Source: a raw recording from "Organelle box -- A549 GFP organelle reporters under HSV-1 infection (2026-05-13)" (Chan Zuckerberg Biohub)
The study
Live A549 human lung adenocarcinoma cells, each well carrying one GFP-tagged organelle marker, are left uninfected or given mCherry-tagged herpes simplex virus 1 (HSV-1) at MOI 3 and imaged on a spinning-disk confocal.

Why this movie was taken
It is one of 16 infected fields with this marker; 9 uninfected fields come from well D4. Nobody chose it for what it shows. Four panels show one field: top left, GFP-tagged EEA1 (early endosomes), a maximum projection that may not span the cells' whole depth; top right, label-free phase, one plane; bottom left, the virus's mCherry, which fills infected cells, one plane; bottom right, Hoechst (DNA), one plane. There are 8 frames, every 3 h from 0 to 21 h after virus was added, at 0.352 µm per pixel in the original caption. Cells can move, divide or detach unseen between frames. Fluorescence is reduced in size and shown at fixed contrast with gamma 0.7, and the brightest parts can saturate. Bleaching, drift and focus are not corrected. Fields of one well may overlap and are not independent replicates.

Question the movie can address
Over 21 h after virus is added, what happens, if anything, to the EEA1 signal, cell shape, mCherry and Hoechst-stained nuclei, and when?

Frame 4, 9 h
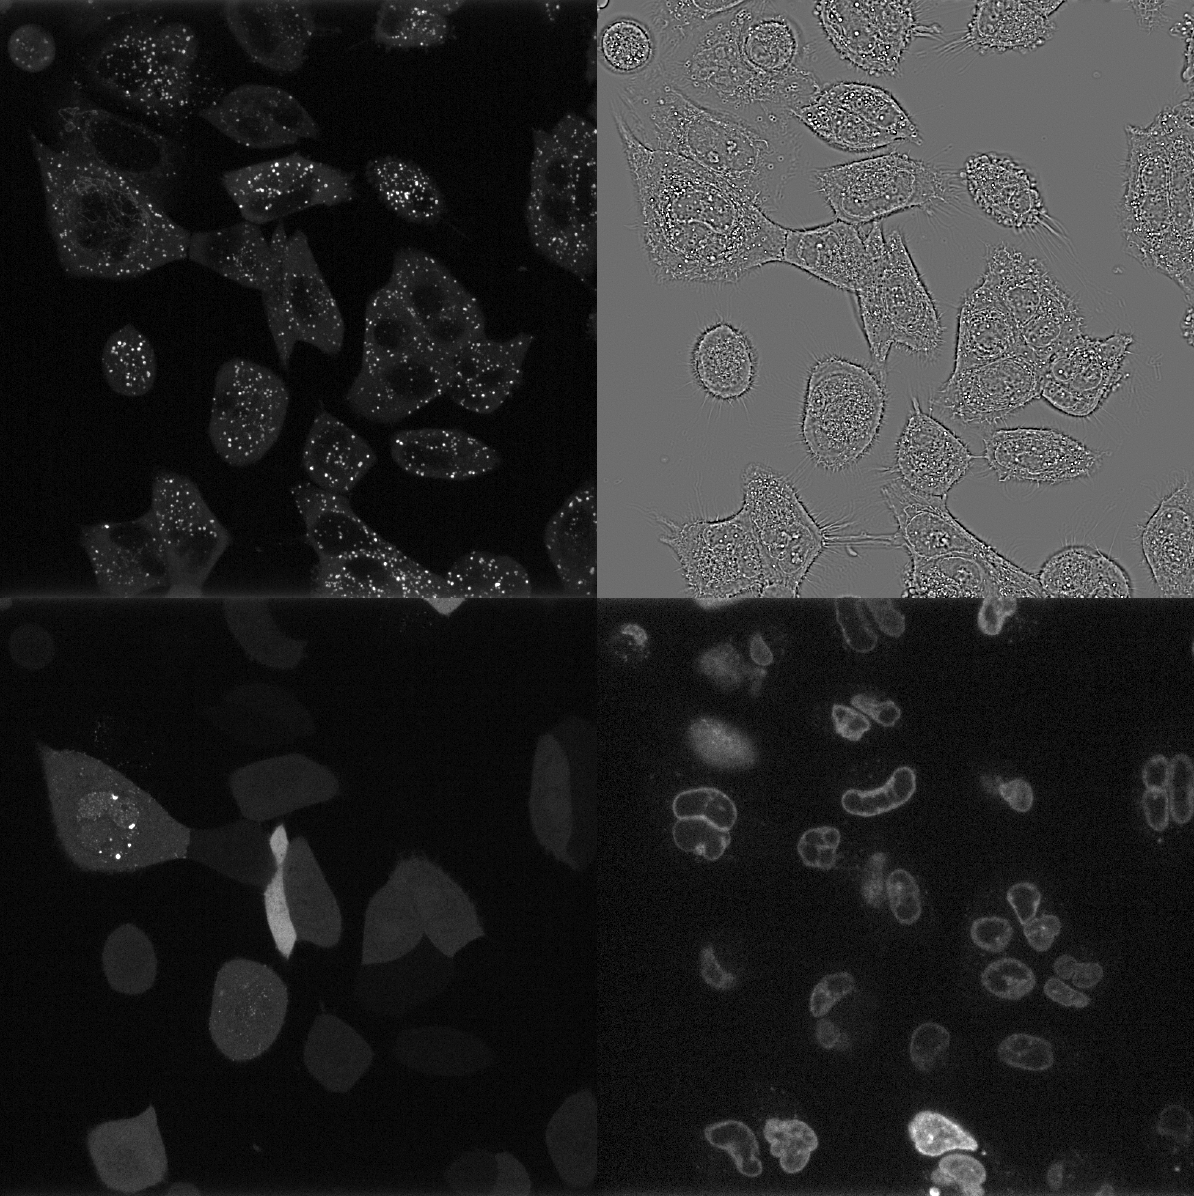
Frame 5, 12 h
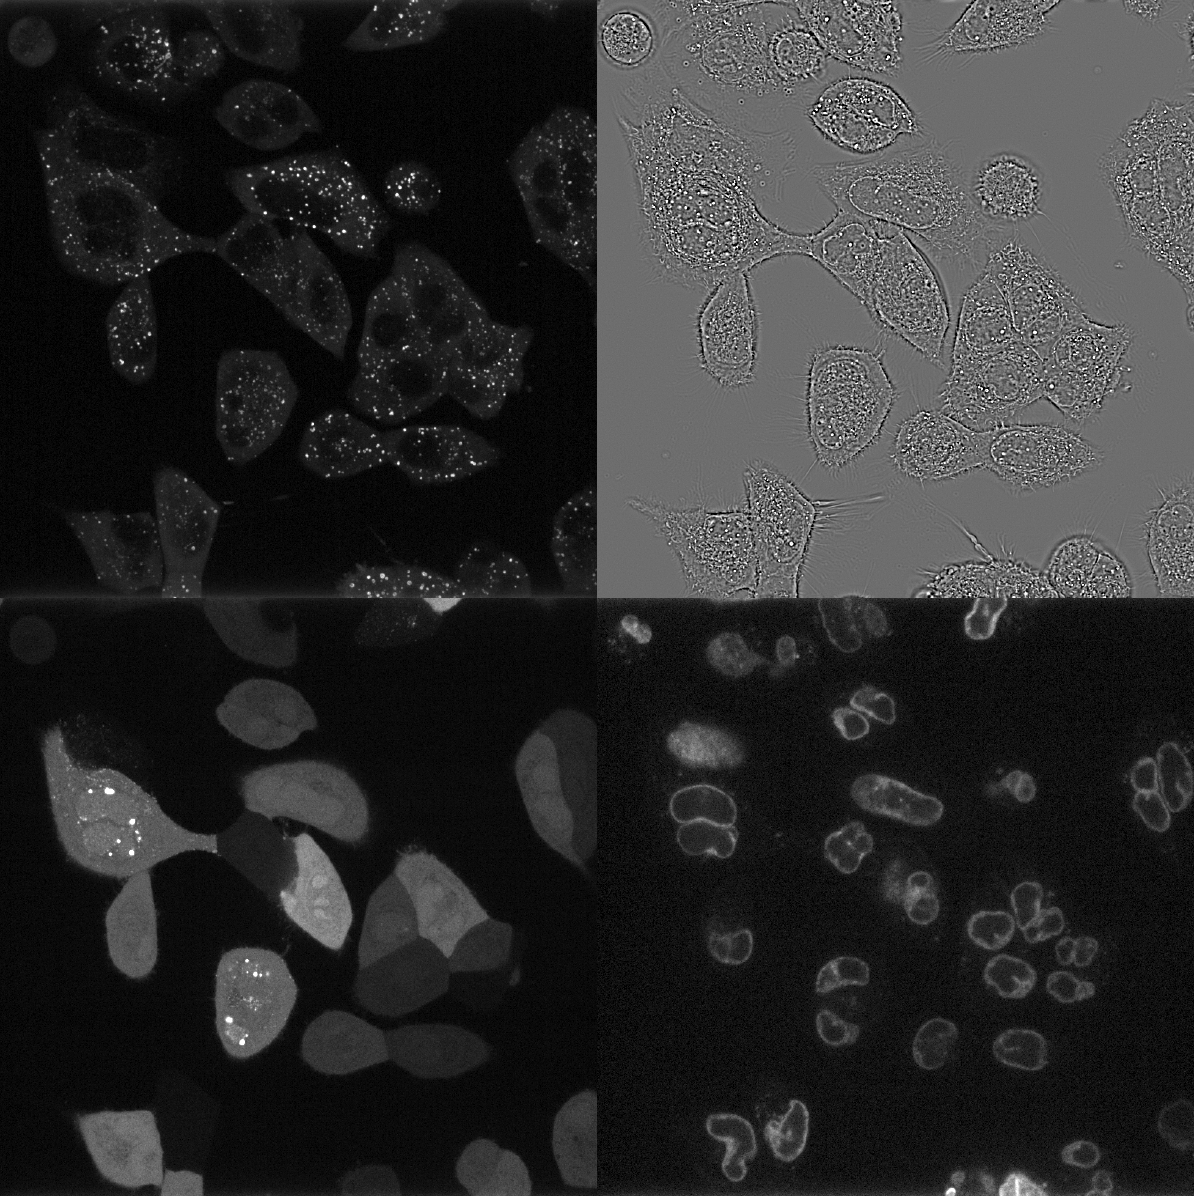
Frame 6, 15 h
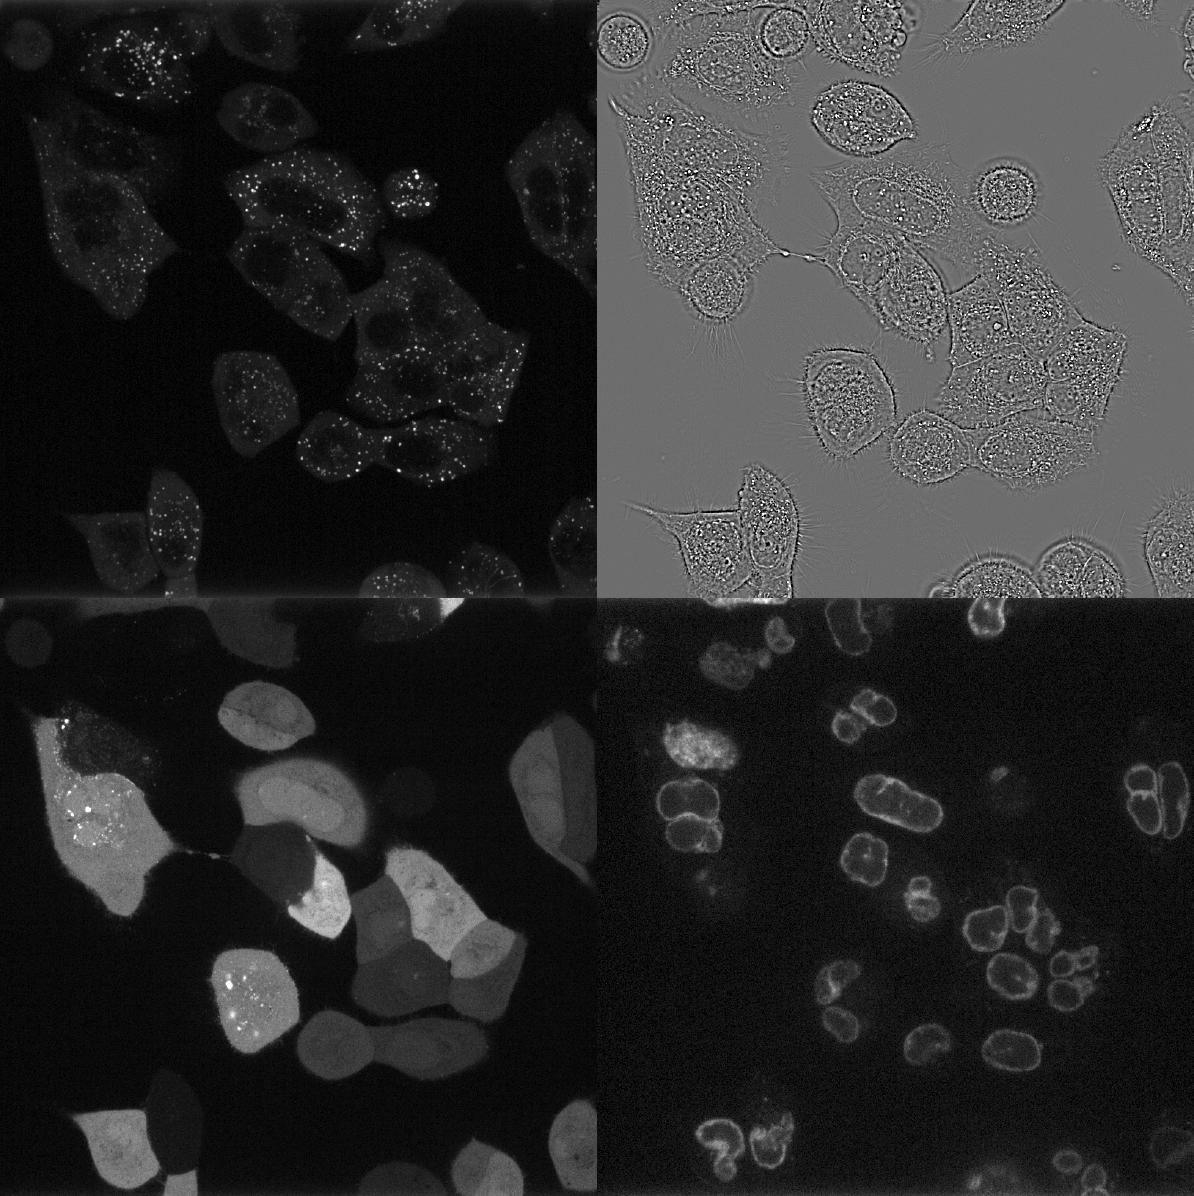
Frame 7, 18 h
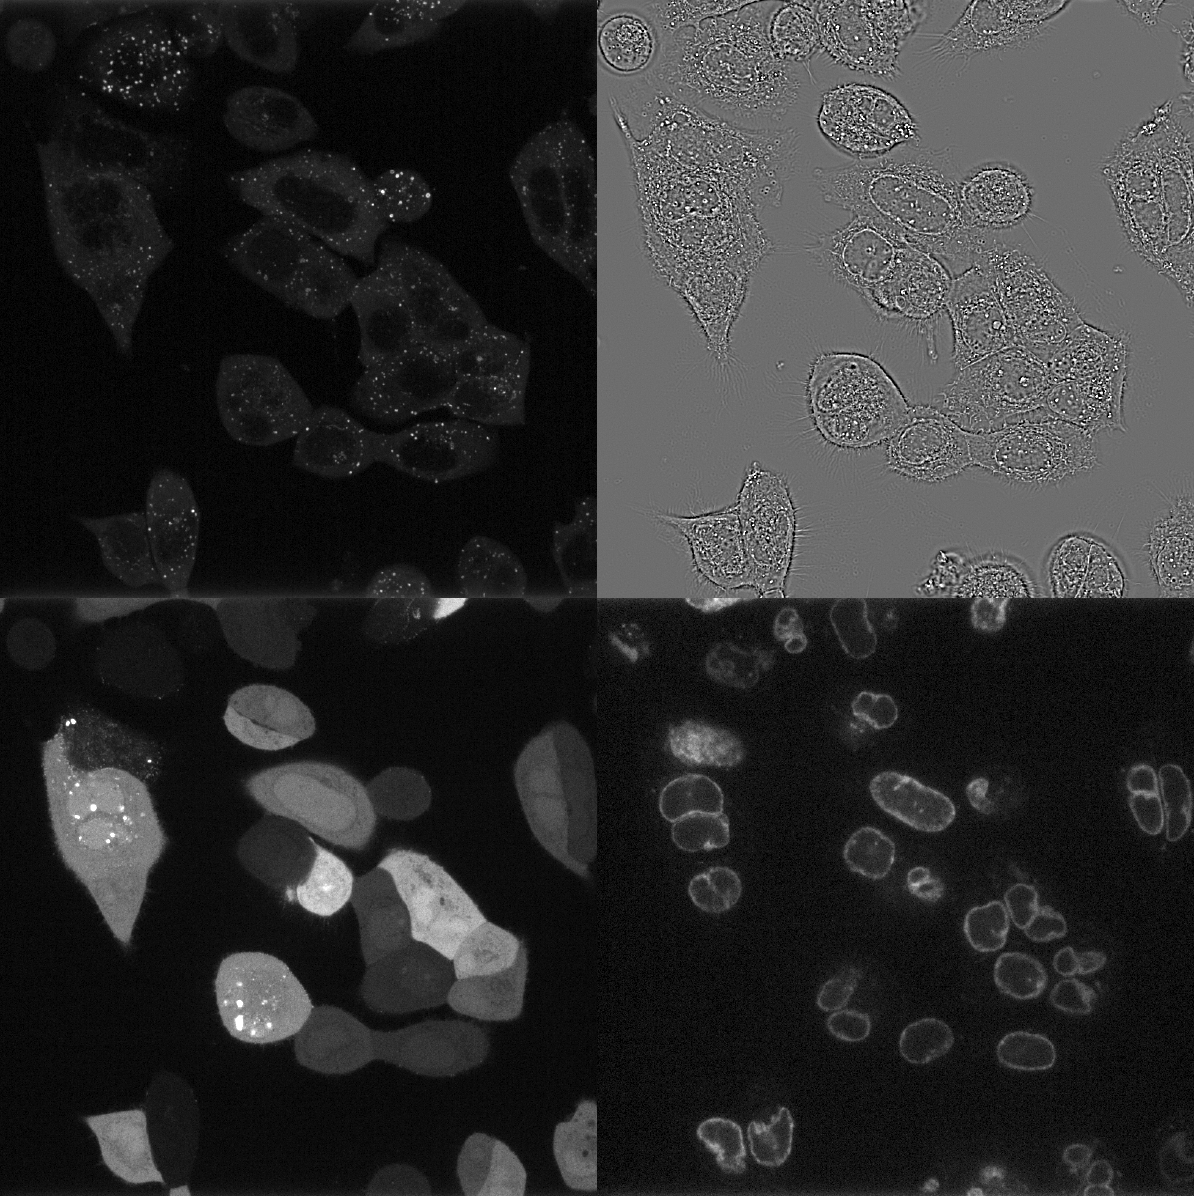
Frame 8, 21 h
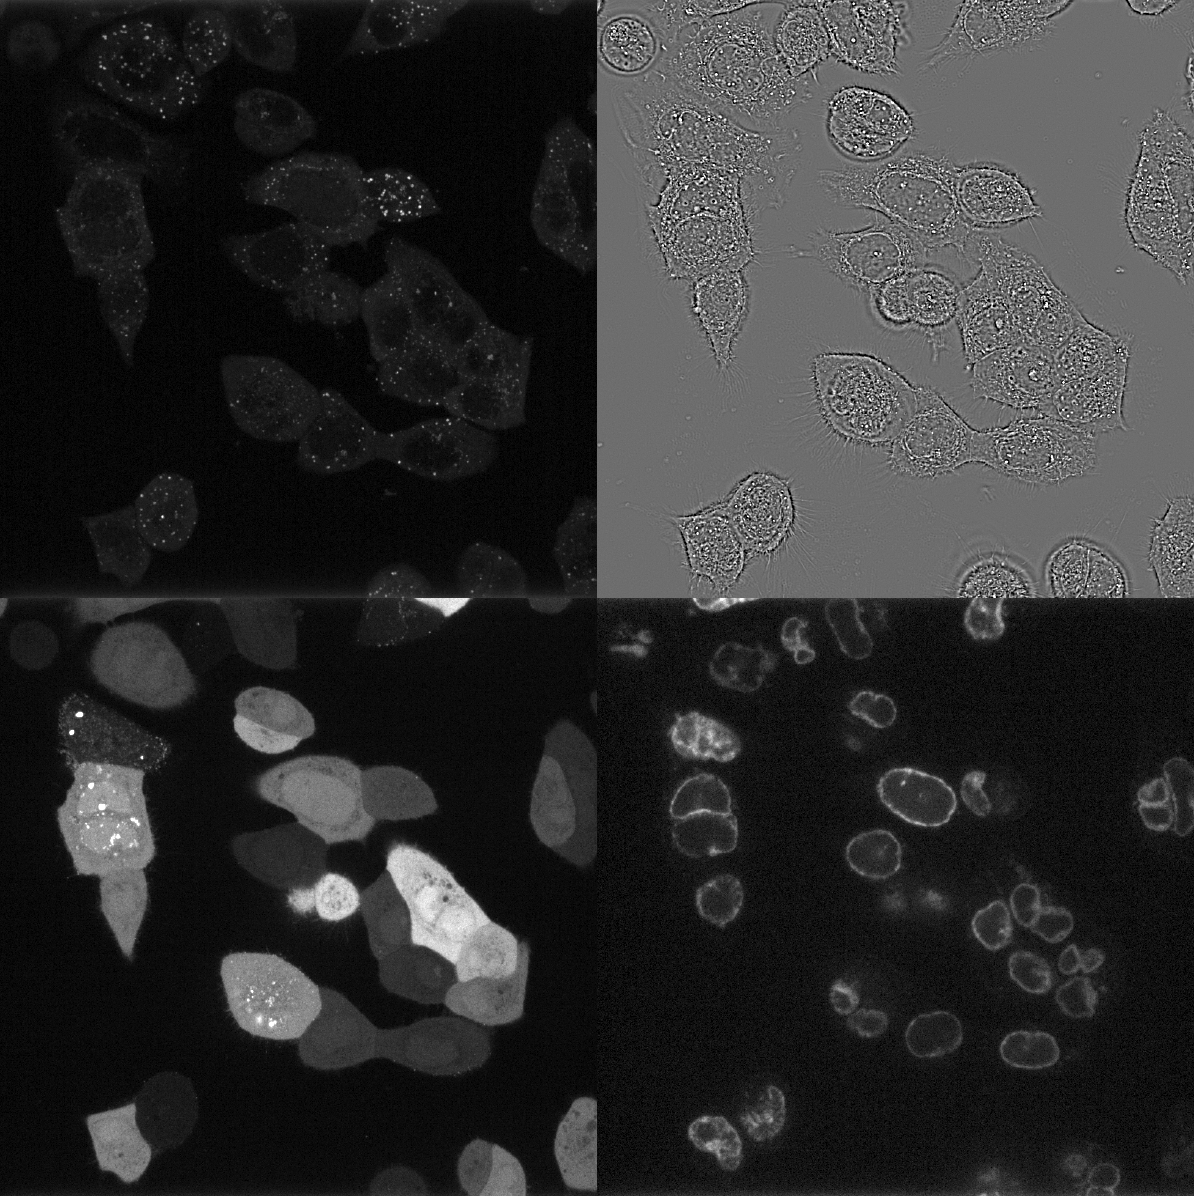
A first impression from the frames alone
An mCherry-speckled cell keeps a filled, clumped nucleus for 12 h beside a strongly infected cell. Seen: discrete mCherry specks from 9 h, later with a few intense foci. Diffuse mCherry stays far below the adjoining broad cell. Hoechst stays filled and mottled, becoming coarsely clumped, while about 70% of nuclei become hollow. Known: nuclear replication compartments normally displace chromatin. Inference: the cell may hold a stalled or abortive infection, or may have taken up tagged virus or debris from its neighbour without replicating it. Slow or late infection is the ordinary alternative.

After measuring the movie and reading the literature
A slow HSV-1 infection, probably not a stalled one
One cell that looked as if its herpes infection had stalled beside a bright neighbour more likely was infected slowly: its virus-linked red signal rose at every step from 9 h and patches empty of DNA appeared in its nucleus by 21 h, although no viral protein was stained to prove it.

The deciding tests cannot be run: no viral protein was stained, there is no z-stack, and filming ends at 21 h before this cell became hollow. What follows concerns one cell.

HSV-1 replicates in nuclear compartments that merge and push host chromatin to the rim (PMC6832731). In the infected fields the median void fraction of nuclei rises from 0 at 6 h to 0.35 at 9 h and 0.62 at 21 h; in two control fields it stays 0. The first reader chose a cell that seemed exempt, with mCherry specks, weak diffuse signal and a full, clumped nucleus, and suggested stalled infection or uptake from the bright neighbour.

The cell is real and unusual. Specks appear at 9 h; the detector finds none in 452 control nucleus measurements. Diffuse mCherry is at most a fifth of the neighbour's at 21 h, and the core/rim Hoechst ratio is in the top 5% of infected nuclei.

But it had not stalled by 21 h. Nuclear mCherry rises in 4 of 4 intervals (4, 18, 42, 62, 77), not explained by spill because nearby medium stays almost dark. Void fraction goes from 0 to 0.19; 1 of 70 control nuclei reaches that at 21 h, and 5 of 73 other infected nuclei are as full. Rounded dark areas are visible in the last frame. They are thinned rather than empty, and the nucleus also came into sharper focus, which may exaggerate the change.

A cell in field_C_4_8 supplies a possible ending: filled at 9 h, patchy with specks, then hollow at 21 h. Counts are small: of 4 tracked infected nuclei filled at 9 h, 2 end hollow; of 9 such controls, none. Two of the four tracks show void falling back, and two nuclei hollowed while very dim, so mCherry and clearing are loosely linked.

Uptake is less easily dismissed than I first wrote. The first specks lie mostly at the nuclear edge (9 of 12) before diffuse signal appears. They could be virus acquired from the neighbour. Yet the neighbour itself showed specks over a nearly dark nucleus at 6 h before turning bright, and the later diffuse nuclear signal argues against uptake alone. Slow infection after such transfer is compatible.

Shrinking mCherry increments leave a later plateau possible. The nucleus is also fuller than most at matched mCherry (9 of 80 as full at 21 h), but its core/rim ratio was extreme before mCherry appeared, so thickness or focus may contribute.

Variation in onset and rate is published (PMC6570482; PMC5671993). The record reports no result. Conclusion: most likely an ordinary slow infection, about 75%; cause and the nature of the specks are untested.

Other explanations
Stalled or abortive infection, about 12%. For: dim, among the fullest infected nuclei, shrinking mCherry increments. Against: mCherry and voids still rising at 21 h. A plateau after 21 h is not excluded.
Uptake of tagged virus or debris without replication, about 8%. For: contact with a bright cell; the first specks sit at the nuclear edge before any diffuse signal; a few saturated foci. Against: diffuse mCherry then rises about twofold higher in nucleus than cytoplasm (42 v 22 at 15 h; thinner cytoplasm may contribute) and chromatin changes. EEA1 overlap shows no excess (p 0.16-0.62 at 12-21 h), but is weak: EEA1 is a projection, mCherry one plane. Uptake of neighbour virus FOLLOWED by slow infection fits equally well and is counted under the main explanation.
Specks or haze from overlap with the broad cell, about 2%. Against: sharp own outline, dark medium beside neighbour, specks across the cell at 21 h after the neighbour retracted.
Focus or nuclear thickness alone making the nucleus look filled then mottled, about 2%: does not explain rising mCherry, but could exaggerate both fullness and late voids.
Autofluorescence/bleed-through or apoptosis, about 1% together: no specks in controls; the cell stays spread.

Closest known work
Nearest: PMC6570482 (opened in part), ICP4-YFP time-lapse at MOI 2: single cells vary in onset and in rate of progression, with a rare abortive group. Same: slow progress as ordinary variation. Differs: fibroblasts, no Hoechst hollowing course.
PMC5671993 (opened in part): live mCherry HSV-1 with Hoechst; onset differs by more than 3 h at MOI 5. Differs: Vero cells, mCherry-NLS, 10-12 h.
PMC6832731 (opened in part): stepwise chromatin marginalisation as small compartments coalesce and enlarge. Same: patchy to rim sequence. Differs: Vero and B cells, no slow individual.
PMC10374626 (opened in part): low (abortive), intermediate (secondary) and high expressors. Differs: fixed HeLa, MOI 0.3.
PMC3432071 (opened in part): tagged VP26 forms nuclear aggregates; relevant to specks only if this virus tags a capsid protein, which the record does not say.
Left as new: only one A549 example of slow chromatin clearing with specks; no new principle.

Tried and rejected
Withdrawn after re-test: 'first specks are nuclear (10 nuclear, 0 cytoplasmic)' as evidence against uptake; 9 of 12 are within 4 px of the nuclear edge and the split depends on the mask.
Spill from the neighbour: rejected for the diffuse signal. EEA1 overlap: no excess, weak. mCherry-Hoechst correlation in the nucleus: -0.37 to 0.17, no consistent sign, not used. Core/rim ratio alone: small folded or thick nuclei score as filled, so a void fraction was added and checked on controls and on a visibly hollowing cell; it depends on threshold and reverses in two tracks. Absolute Hoechst brightness falls with time in controls too, not used. Automatic tracking retained only 24 of 83 infected nuclei, so the 2 of 4 count is small and may favour still cells.
Display and sampling: mCherry and Hoechst are single planes, so nuclear thickness, focus or a cell above another can alter fullness and speck position; the EEA1 projection can make false overlap or hide true overlap. Gamma was inverted with an unknown black point, so ratios are approximate; saturation caps the neighbour. Three-hour gaps can hide events. No averaging could create the specks or the voids seen in single frames. Infected fields share one well.

